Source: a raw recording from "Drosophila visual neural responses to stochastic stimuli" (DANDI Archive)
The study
The authors image neurons of the motion-detection circuit in the optic lobe of living fruit flies during visual stimulation. They alter ion channel expression in single cell types to ask how the timing of excitatory and inhibitory inputs to the direction-selective T4 and T5 cells bears on speed tuning.

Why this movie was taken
It is one of many recordings made to measure the response dynamics of individual cell types, not chosen for what it shows, and may be uneventful. This is a female control fly with no manipulation listed; other files show Tm3 with RNAi against the calcium channel cacophony. One panel: two-photon fluorescence (930 nm) of axons of Tm3, excitatory medulla inputs to T4, with GCaMP6f (brighter when calcium rises). The clip runs 0 to 59.69 s, 195 frames, each averaging 4 raw frames, about 0.31 s apart; times assume 13 Hz (the series header says 3 Hz, taken to be an error). It is an excerpt (raw frames 5697-6476 of 11369), lightly smoothed, with fixed contrast and no bleaching correction. Stored frames appear already motion-corrected, so black margins or jumps can occur. Horizontal stripes or uniform flicker are probably stray stimulus light. Stimulus content and times, scale and orientation are not recorded.

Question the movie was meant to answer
How does calcium in control Tm3 axons vary over time during a session with visual stimuli?

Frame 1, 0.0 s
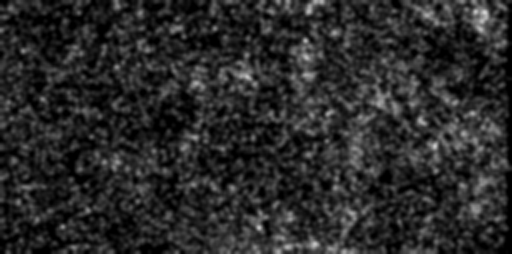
Tm3 neurons carry news of brightening to the motion detectors of the fly's eye. From other work, photoreceptors drive the lamina cell L1, whose glutamate probably inhibits its targets. When light rises, L1 hyperpolarizes, that inhibition lifts, and Tm3 depolarizes. Voltage-gated calcium channels, including the Cav2-type channel cacophony, then admit calcium at the axon terminals, and acetylcholine released in the deep medulla excites T4 dendrites. T4 compares this quick, transient excitation with inputs from neighbouring columns that have different timing, so Tm3 kinetics can affect which speeds T4 prefers.

This control fly has its normal channels, and GCaMP6f reports how far calcium in the axons rises and how fast it clears while visual stimuli play. Each averaged frame spans about 0.3 s, so brief transients will be blunted.

At the start the axons look close to rest. GCaMP6f is dim, with faint patches, probably groups of terminals in different columns, barely above photon noise and somewhat denser toward one side of the field. Resting GCaMP6f is weak, so low calcium fits, but low expression or a plane that only grazes the terminals would look similar. A single frame cannot separate slightly active terminals from better-labelled ones; the coming changes can.

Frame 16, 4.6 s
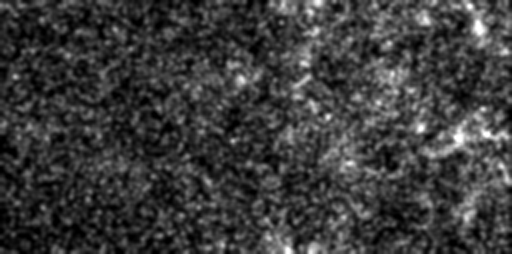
Calcium has probably risen in most of the well-labelled Tm3 terminals together. From 0 to 4.0 s the axons stayed near their starting level, with only a weak, brief brightening around 3.1 s. GCaMP6f starts to climb at 4.3 s, and by 4.6 s the side of the field that was already denser is about 50% brighter on average. The faint patches brighten almost in place, and a thin branching process with swellings, probably neurite and boutons, emerges from one of them. This supports reading those patches as labelled terminals.

A brightening stimulus could do this by lifting L1 inhibition, so that depolarized boutons admit calcium through their voltage-gated channels. The sparsely labelled side gains less than half as much, so the rise follows the label, and uniform stray light is unlikely to be its main source. The tissue hardly shifts sideways during the rise, which favours calcium. But fine branches appearing so crisply could also mean movement in depth brought them into the focal plane. Repeated rises and decays in the same terminals would settle this better.

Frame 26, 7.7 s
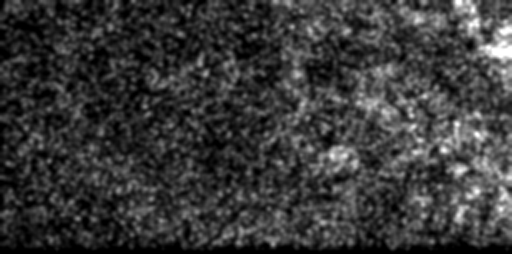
Calcium stays raised across the well-labelled Tm3 terminals, and one terminal at the edge of the field now stands out. Between 4.6 and 7.7 s the average GCaMP6f signal on that side dips at 6.2 s to about a quarter above its starting level, then returns to about 50% above it. This is a sustained response of many columns, as continued depolarization or repeated brightening would give.

The outer edge terminal was already above its starting level at 4.6 s. It seems to brighten from 6.2 s and is strong by 7.1 to 7.7 s, but the tissue slides over the same second so that more of this terminal enters the field. Part of its rise is therefore displacement, and a response confined to one column is not shown. Its inner neighbour, fully in view, keeps roughly the raised level it reached at 4.6 s.

The branching process seen at 4.6 s loses its crisp outline by 5.2 to 5.5 s, leaving scattered spots. Calcium clearance could be that quick, but margins at 5.2, 5.5 and 7.7 s show that the brain was moving, so the process may have slipped out of focus.

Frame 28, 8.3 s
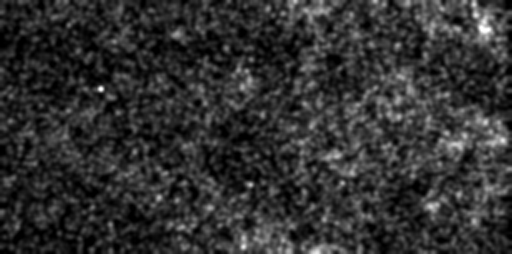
Most Tm3 terminals still hold raised calcium, although the population signal has begun to fall. Averaged over the well-labelled side, GCaMP6f drops from about 50% above its starting level at 7.7 s to about 20% above it at 8.3 s, and terminals toward the middle of the field dim modestly. If the depolarization is ending, calcium channels close and buffers, pumps and exchangers begin to remove calcium from the boutons. In other neurons GCaMP6f signals fall over a few tenths of a second, so this speed is plausible.

The outer edge terminal, saturated at 7.7 s, cannot be read in the same way. The tissue shifts abruptly between 8.0 and 8.3 s, carrying that terminal out of the field, so its loss is mainly displacement. The compact spot that remains at 8.3 s is its inner neighbour, which keeps almost the same brightness through the shift. Calcium there is probably still raised. The same shift brings labelled patches into view along another edge.

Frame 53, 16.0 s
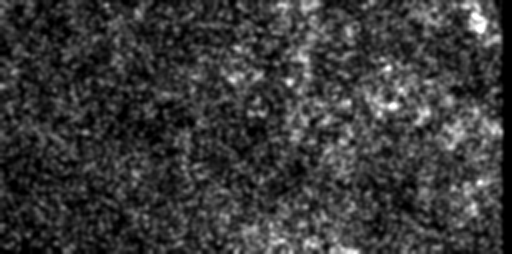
Calcium has probably risen again in many Tm3 terminals at once. The first response outlasted 8.3 s, with GCaMP6f on the well-labelled side returning to near its starting level only by 9.5 s, after roughly five seconds of activity. The axons then sat near rest until 13.8 s, apart from a weak brightening of one central cluster at 12.3 s. A new rise starts at 14.2 s, about ten seconds after the first. It dips at 14.8 s, recovers at 15.4 s and is highest at 16.0 s, in the central clusters, their neighbours and the inner edge terminal. The sparsely labelled side gains much less, which argues against uniform stray light.

The outer edge terminal that was bright near 7 s now lies largely outside the field, so its calcium cannot be followed here. The repeat in the same clusters favours renewed calcium entry, perhaps as brightening reached several columns together, with clearance keeping calcium low in between.

A margin on the well-labelled side is wide at 16.0 s, but margins on that side were also present during the dim interval from about 9 to 13 s. Sideways shift therefore explains the brightening poorly; movement in depth is not excluded.

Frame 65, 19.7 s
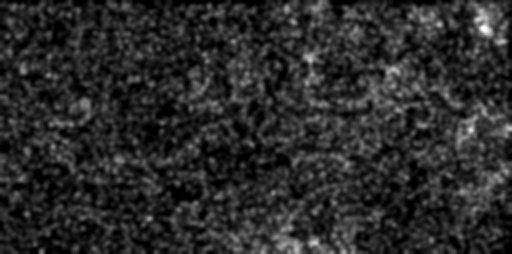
Calcium has probably fallen in most Tm3 terminals, though not in one smooth decay. GCaMP6f drops across the well-labelled side by 16.6 s, partly recovers by 16.9 to 17.8 s in the central cluster and the terminals near the field's edge, then is close to rest by 18.5 s and remains low at 19.7 s. The whole episode, from 14.2 to 18.2 s, lasted about four seconds, and the dips within it could be repeated, unequal entries of calcium before pumps and exchangers restored low levels. With stimulus times unknown, this is a guess.

The inner edge terminal remains the brightest. It dims to roughly its earlier resting level by 18.8 s, and that level is higher than in other terminals, so dense label explains its persistence more simply than calcium that stays raised.

The margin seen at 16.0 s persists, narrower, at 16.6 and 17.8 s, while brightness falls and rebounds. Sideways shift therefore does not follow the signal, but movement in depth would leave no margin and remains possible.

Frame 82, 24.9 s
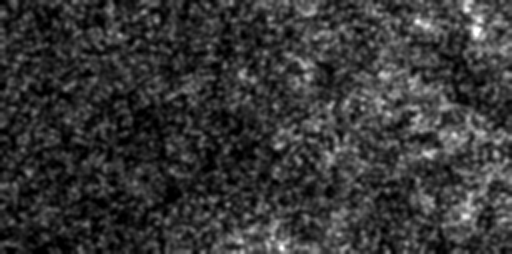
Calcium has probably begun to rise again in many Tm3 terminals after more than five seconds near rest. From 18.5 to 24.0 s the axons stay dim, with only small flickers in single clusters. The rise starts at 24.3 s, and by 24.9 s GCaMP6f is clearly higher across much of the well-labelled side, in the central terminals, those toward the field's edge and the fainter material between them. The sparsely labelled side hardly changes. A brightening that reached many columns within a second could depolarize their boutons together, and on average this response is already almost as strong as that at 16.0 s.

The three episodes so far began at 4.3, 14.2 and 24.3 s, ten seconds apart. A repeating stimulus would explain that regularity well, although its times are not recorded.

The dark margin present for most of 21.5 to 24.0 s is gone at 24.9 s, whereas at 16.0 s a margin on the same side accompanied brightening. One fixed sideways shift therefore cannot explain these rises, though the brain moved here too, and a focus change remains possible until the decay is seen.

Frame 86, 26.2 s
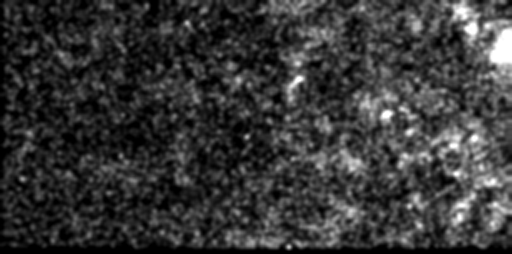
Calcium keeps rising in the Tm3 terminals, and the outer terminal at the field's edge has probably taken in a large load. This is the terminal that was bright near 7 s. Its first appearance at 25.2 s owes something to movement, because the tissue had just slid so that it came into view. From 25.2 to 26.2 s, however, it sits in nearly the same place while its GCaMP6f brightens by about a further 50%, saturates and spreads to its largest area. Sustained depolarization would keep calcium channels open and let entry outpace clearance.

Other terminals also gain. The clusters on the well-labelled side are brighter at 26.2 s than at 24.9 s, and a short central process and several bouton-like spots sharpen. The response is thus shared, with the outer terminal brightest; columns viewing different places, or denser label there, could account for the difference.

The outer terminal changes shape from frame to frame and margins appear from 25.5 s, so movement in depth could still contribute, particularly to the sudden sharpness of the fine structures.

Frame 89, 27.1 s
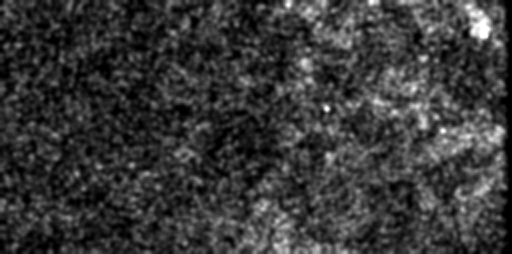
Calcium in the Tm3 population has probably just passed its peak. GCaMP6f averaged over the well-labelled side is highest at 26.8 s, about 70% above its resting level, and is still about half above rest at 27.1 s. The inner edge terminal is brightest at 27.1 s, so entry probably continues there, or clearance has yet to catch up, while the average begins to fall.

The outer edge terminal breaks into smaller bright pieces by 26.5 s but is still bright at 26.8 s, then is gone from view at 27.1 s. That loss is mostly displacement: in that frame the tissue shifts back and a margin cuts into the same edge, while neighbouring terminals move with it. How fast calcium clears from this terminal therefore cannot be judged here.

The central process and crisp boutons of 26.2 s blur into softer patches although the average signal is not lower. That suggests a focus change rather than calcium clearance, and shows that fine structures are poor guides to calcium in this recording.

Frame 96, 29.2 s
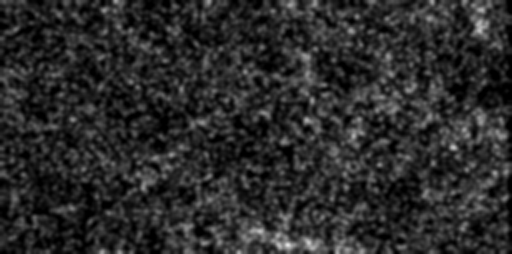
Calcium has probably drained back toward rest in most Tm3 terminals, including the inner one beside the field's edge. That terminal's GCaMP6f stays high until about 28.0 s, weakens through 28.3 and 28.6 s and is only a faint patch at 29.2 s. The surrounding patches on the well-labelled side fade over the same interval, with entry probably falling below what pumps and exchangers remove. The episode that began at 24.3 s has lasted a little over four seconds, much like the two before it.

The tissue shifts only slightly during this decline, so the terminals dim nearly in place. The inner terminal's earlier brightness was therefore not just dense label, though a slow focus drift could also dim it.

The central cluster sharpens into two spots at 27.7 s and fades by 28.3 s, too brief to separate a small calcium entry from movement. A group at another edge of the field remains visible at 29.2 s; it is also visible in other dim frames, so denser label there is the simpler explanation.

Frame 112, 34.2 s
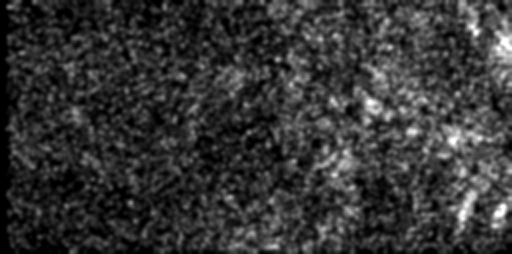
Calcium has probably risen again in many Tm3 terminals after about five seconds near rest. Until 33.8 s the axons stay dim, apart from brief flickers in the two terminals near the field's edge, and the group at the other edge fades. By 34.2 s, within a single frame interval, GCaMP6f on the well-labelled side is about 50% higher, in the outer edge terminal that loaded at 26.2 s, in the central clusters and in two elongated structures, probably axon segments or boutons. The sparse side gains little.

Episodes have now begun at 4.3, 14.2, 24.3 and 34.2 s. A stimulus repeating every ten seconds could depolarize the terminals at that interval, but without stimulus times this remains an inference.

A margin lies on the sparse side, so the brain has shifted. The outer terminal had already been brought into view by 33.5 s, however, and was still dim there and at 33.8 s. Its brightening at 34.2 s therefore needs a calcium rise or a change in depth. One elongated structure lies where a process brightened in earlier episodes; the sharpness of both may partly reflect focus.

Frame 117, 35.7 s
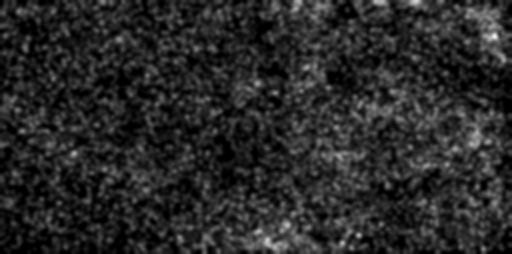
Calcium has probably fallen back in most Tm3 terminals, with the outer edge terminal holding it longest. The central clusters lose most of their GCaMP6f signal by 34.8 s, whereas the outer terminal is still strong at 35.1 s and only weakens by 35.4 s. The tissue keeps nearly the same sideways position from 34.2 to 35.4 s, so the comparison between terminals is a fair one. Entry there may have lasted longer, or a larger load may have taken pumps and exchangers longer to remove.

The margin on the sparse side persists while the central clusters dim, so sideways shift alone does not explain their fall. At 35.7 s the brain shifts and the outer terminal is carried out of view, so its last decline cannot be followed. The faint spot now seen near that edge is its inner neighbour, moved outward.

The two elongated structures nearly vanish at 34.8 s and faintly return at 35.1 s, which suggests focus changes more than calcium. Patches at two other edges at 35.7 s were probably brought in as the brain shifted.

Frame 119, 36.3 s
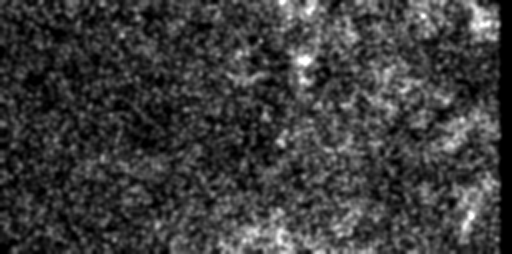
Calcium has probably risen again in several Tm3 terminals, about two seconds after the rise at 34.2 s. GCaMP6f begins to recover at 36.0 s, then by 36.3 s climbs sharply in a compact central cluster, in the inner edge terminal and in patches across the well-labelled side. The sparse side gains about a third as much. Renewed depolarization could reopen calcium channels before the columns had rested for long. Earlier episodes also held more than one peak within four to five seconds, as at 16.0 and 17.8 s, so this second rise probably belongs to the episode that began at 34.2 s. A stimulus whose brightness fluctuates during each presentation could produce such peaks, but this is a guess.

The brain also shifted: a margin now cuts into the well-labelled side, opposite to that at 34.2 s, and the outer edge terminal is out of view. The margin appears by 36.0 s and hardly widens while the central cluster brightens nearly in place, so sideways displacement explains that rise poorly. An elongated process near the edge sharpens too, which leaves focus change possible.

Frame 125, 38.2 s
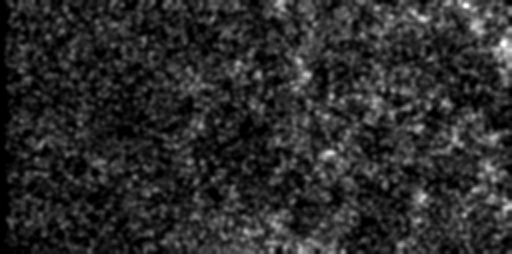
Calcium has probably peaked and fallen again in most Tm3 terminals, completing a second, brief response within this episode. GCaMP6f rises further in the central clusters and surrounding patches by 36.6 s, while the inner edge terminal is brightest and saturated at 36.9 s. That terminal has dimmed by 37.2 s, the central cluster fades by 37.5 s, and the average is near rest by 38.2 s. As depolarization ends, closing calcium channels would let pumps and exchangers outpace entry. Two rises with partial clearance between them fit transient ON responses to two brightenings, though stimulus times remain unknown.

The decline is not uniform. A lower terminal on the well-labelled side, which brightened later than the central cluster, is still about twice its resting level at 38.2 s, so its column may have been driven later.

The margin on the well-labelled side shrinks steadily while signals rise and then fall, so sideways shift explains this response poorly. At 38.2 s the tissue shifts the other way and the outer edge terminal comes back into view. It is brighter than in comparable dim frames, so it has probably kept raised calcium.

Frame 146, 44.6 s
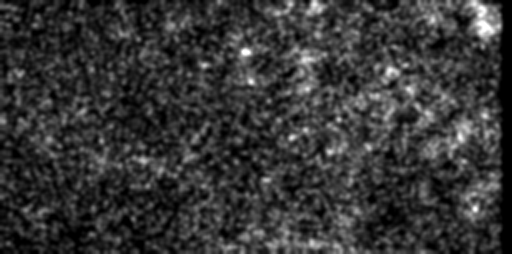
Calcium has probably risen again in many Tm3 terminals, starting a new episode. The previous one had not ended at 38.2 s: at 38.8 s both edge terminals and several clusters brightened once more before GCaMP6f fell to near rest by 39.4 s, about five seconds after that episode began. A small recovery at 40.3 to 42 s, clearest in the central cluster, then faded, and the axons were at their dimmest from 42.8 to 44.0 s. GCaMP6f starts to rise at 44.3 s, and by 44.6 s it is clearly higher in the inner edge terminal, the central cluster and patches across the well-labelled side. Renewed depolarization could have reopened calcium channels in several columns within a second. This onset again comes ten seconds after the last, at 34.2 s.

The sparse side gains about half as much this time, so diffuse signal, perhaps out-of-focus axons, contributes to the rise. The brain shifted before 44.0 s, and the tissue then keeps almost the same sideways position while the inner terminal doubles in brightness. Sideways displacement therefore explains this rise poorly. Two compact central spots sharpen abruptly, so focus change remains possible; decay in place would favour calcium.

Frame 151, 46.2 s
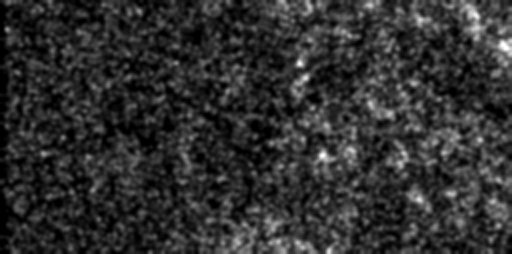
Calcium has probably peaked and fallen again in the Tm3 terminals. The inner edge terminal is brightest at 44.6 to 44.9 s, whereas the population average on the well-labelled side peaks at 45.2 s and is still high at 45.5 s. GCaMP6f then falls through 45.8 s and is much lower by 46.2 s. Patches farther along the well-labelled side reach their maximum only at about 45.5 s. The columns may therefore have been stimulated slightly one after another, although the differences are only one to two averaged frames.

The rise and the first part of the decline happen almost in place, with the margin on the well-labelled side changing little until 45.5 s. That favours calcium entry over sideways displacement, though not over focus change. The sparse side also brightens strongly at 45.2 to 45.5 s, more than in earlier responses, so a focus change or diffuse signal from out-of-focus axons probably adds to this peak.

From 45.8 s the brain shifts, and by 46.2 s the outer edge terminal is brought into view as a bright spot, as at 38.2 s. The main dimming coincides with this shift, so it is less certainly calcium clearance alone.

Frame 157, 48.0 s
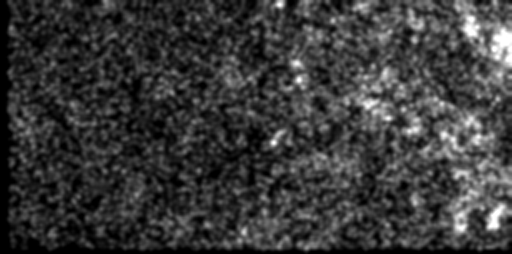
Calcium has probably risen again in many Tm3 terminals, about three seconds after the rise at 44.6 s and within the same episode. GCaMP6f is low across most axons by 47.1 to 47.4 s, begins to recover at 47.7 s, and by 48.0 s is clearly higher in the two terminals at the well-labelled edge and in patches across that side, with less gain on the sparse side. Renewed depolarization could have reopened calcium channels in several columns, and a second rise soon after the first resembles that at 36.3 s after 34.2 s.

A lower terminal was already strongest at 46.5 to 46.8 s. It has weakened by 47.1 s but stays well above its resting level and shows no sharp jump at 48.0 s, so columns may be driven at different times.

The sparse-side margin narrows from 47.4 s. The outer terminal dims at 47.4 s and brightens at 47.7 s in a similar position, and its inner neighbour, fully in view, brightens too, so displacement alone does not explain the rise. Two crisp bouton-like structures reappear where the elongated pair stood at 34.2 s, and a short central process sharpens, as a new margin opens along another edge. Movement probably contributes there.

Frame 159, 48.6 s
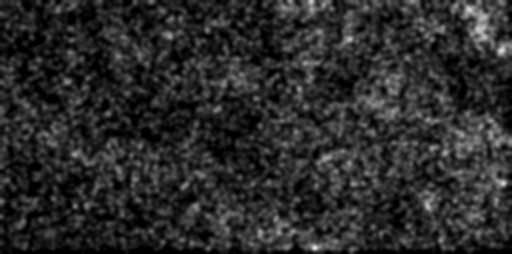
Calcium has probably begun to clear from most Tm3 terminals, ending this second response about a second after it began. GCaMP6f weakens stepwise in the patches across the well-labelled side at 48.3 and 48.6 s, about four seconds after this episode started, and closing channels would let pumps and exchangers dominate. The inner edge terminal dims less steeply and stays moderately bright, well inside the field, so calcium decline is plausible there.

The outer edge terminal is still saturated at 48.3 s and shrinks to a small spot at 48.6 s. The tissue shifts back abruptly between those two frames and carries most of this terminal out of the field, so that loss is mainly displacement. Its brightness at 48.3 s, when the central patches had already begun to weaken, does fit longer entry or slower clearance there, as at 34 to 35 s.

The two crisp boutons and the short central process lose definition within a single frame, faster than the surrounding patches fade. The sparse-side margin had vanished by then, so a focus change probably explains their loss better than clearance.

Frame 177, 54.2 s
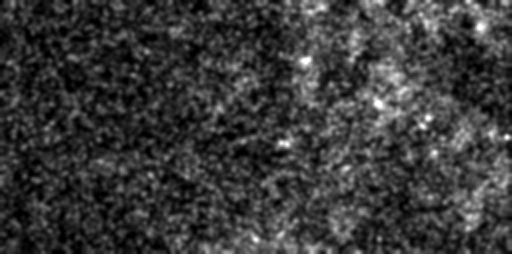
Calcium has probably risen again in many Tm3 terminals, after about three seconds near rest. At 49.5 s the inner edge terminal, the central cluster and a lower cluster were partly bright again, a weak tail to the previous episode. GCaMP6f weakens by 50.5 s and stays low from 51.4 to 53.8 s. Within a single frame interval after that, the central clusters and patches across the well-labelled side brighten together by about 50%, while the sparse side hardly changes. Renewed depolarization could have reopened calcium channels in several columns. The inner edge terminal becomes only a compact bright spot, so it does not dominate this time.

The six episodes have now begun at 4.3, 14.2, 24.3, 34.2, 44.3 and 54.2 s, a cycle of ten seconds that varies by no more than a frame. Spontaneous activity would rarely keep such time, so a repeating stimulus is the likely driver, though its record is missing.

No clear margin accompanies the rise, so a large sideways shift is unlikely. Several crisp bouton-like spots, absent at 53.2 s, may nevertheless have come into focus; their decay is not yet seen.

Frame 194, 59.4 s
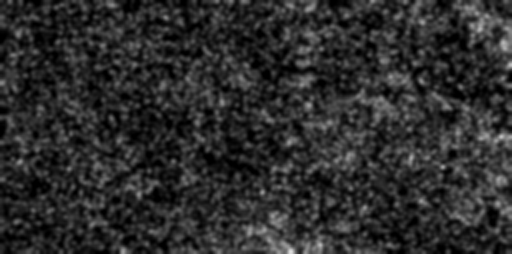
Calcium has probably stayed raised, in several unequal waves, from 54.2 to 58.8 s, and then fallen close to rest. The central cluster and inner edge terminal are bright at 54.5 s, weaker at 55.4 s and bright again at 55.7 s. GCaMP6f dips at 56.3 s and partly recovers from 56.9 s. A stronger wave follows at 58.2 to 58.5 s, and by 59.4 s most signal is gone. Between the waves, the average on the well-labelled side stays a little above its resting level. The episode lasts between four and five seconds, as the earlier ones did. The cluster returns almost exactly in place, which favours renewed calcium entry followed by clearance.

Several crisp spots of 54.2 s vanish by 55.1 s, before the cluster fades, and fine processes sharpen only at 58.5 s, so focus changes probably contribute. At 59.4 s patches at the edge suggest displacement too.

The onset of each episode is regular, but the timing of the waves inside it is not: strong later peaks come roughly 2, 3 and 4 s after the first at 34.2, 44.6 and 54.2 s. That would fit a stimulus presented every ten seconds whose light changes irregularly during each presentation, though this is a guess.

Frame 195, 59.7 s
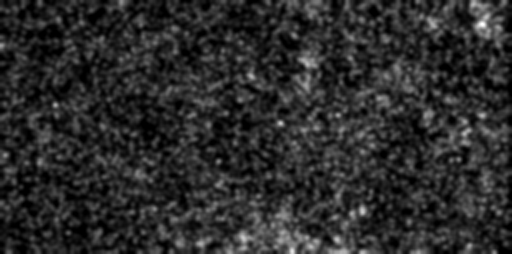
Calcium stays low in most Tm3 terminals, and no new response begins before the clip ends. GCaMP6f across the well-labelled side remains near the photon noise, with the central cluster only faintly visible, no more than the flicker between neighbouring frames. Entry through calcium channels is probably small here, with pumps and exchangers holding the boutons near rest.

The main change is probably movement. The patch near the well-labelled edge now lies further inside the field and a narrow margin opens beside it, so its fuller outline needs no calcium rise. That margin appears while most axons are dim, again arguing that sideways shift alone does not brighten them. The group at another edge stays visible, through displacement, denser label or some remaining activity.

Over the minute, these control axons showed six episodes of raised calcium, one every ten seconds, each lasting about four to five seconds and made of several unequal peaks, with low calcium between. That fits repeated visual drive of transient ON cells, but without stimulus times or a calcium-independent marker, its source and the contribution of focus changes cannot be settled.

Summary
Tm3 neurons carry brightening signals to T4. From other work, rising light relieves L1's probable inhibition, Tm3 depolarizes, and calcium enters its terminals and drives acetylcholine release onto T4 (PMC6845231, PMC5435463). As entry stops, buffers, pumps and exchangers restore low calcium.

Here, GCaMP6f in the axons rose in six episodes that began at 4.3, 14.2, 24.3, 34.2, 44.3 and 54.2 s, one every ten seconds. Each lasted about four to five seconds, involved most terminals on the well-labelled side, and held several peaks, for example 16.0 and 17.8 s, 34.2, 36.6 and 38.8 s, or 45.2 and 48.0 s. Peak signal there was about 45 to 70% above rest, background included. Between episodes the axons returned to nearly the same low level, and at 59.7 s they were about as dim as at 0 s, so there was no obvious lasting change. Brain movement continued throughout and carried one outer edge terminal in and out of the field.

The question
The movie answers this largely. Calcium in control Tm3 axons varies as a ten-second cycle of activity and rest, probably locked to a repeating stimulus. One other control fly from the dataset shows the same cycle, starting at the same point counted from the start of the recording; a second control shows no clear cycle, and two flies with cacophony RNAi also cycle at ten seconds. Light-driven timing is therefore likely, though stimulus times are missing. The best evidence that the rises are calcium is where terminals change nearly in place: the rises at 4.3 to 4.9 s and 44.0 to 44.9 s, the outer terminal's brightening at 34.2 s after it had already entered the field, the rise and fall at 36.0 to 37.8 s, and the fall at 28.0 to 29.2 s. The dim frames at 0, 19.7 and 59.7 s show the baseline.

Brightness gain follows labelled structure, and the darkest tissue gains little, so uniform stray light is not the main source. Focus changes could still contribute. Latency cannot be measured, and 0.3 s averaging with GCaMP6f's own kinetics blurs fast components.

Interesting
1. Terminals differ in how long they stay bright. The outer edge terminal outlasted the central clusters at 34.5 to 35.4 s, while the tissue held its position. Its column may receive longer stimulation, or it may clear calcium more slowly. Moderate confidence in the difference, low in its cause; its disappearances at 8.3, 27.1, 35.7 and 48.6 s were mainly displacement. Test: map receptive fields, then compare responses to matched local flashes in a larger field.

2. The cycle is regular but its contents are not. Episode onsets keep to ten seconds within about a frame, whereas peaks inside them differ in number, size and timing. A stimulus with irregular light changes, shown for about five seconds and followed by rest, could do this. High confidence in the cycle, low in the cause of the inner peaks. Test: align to the stimulus record and repeat in darkness.

3. Sideways brain position explains little of the central clusters' brightness, either in active or in resting periods, although sharp fine structures come and go with movement. Behavioural state could still modulate Tm3, or focus shifts could add to the peaks. Low confidence in modulation. Test: record leg movement and co-express a calcium-independent fluorophore during volumetric imaging.

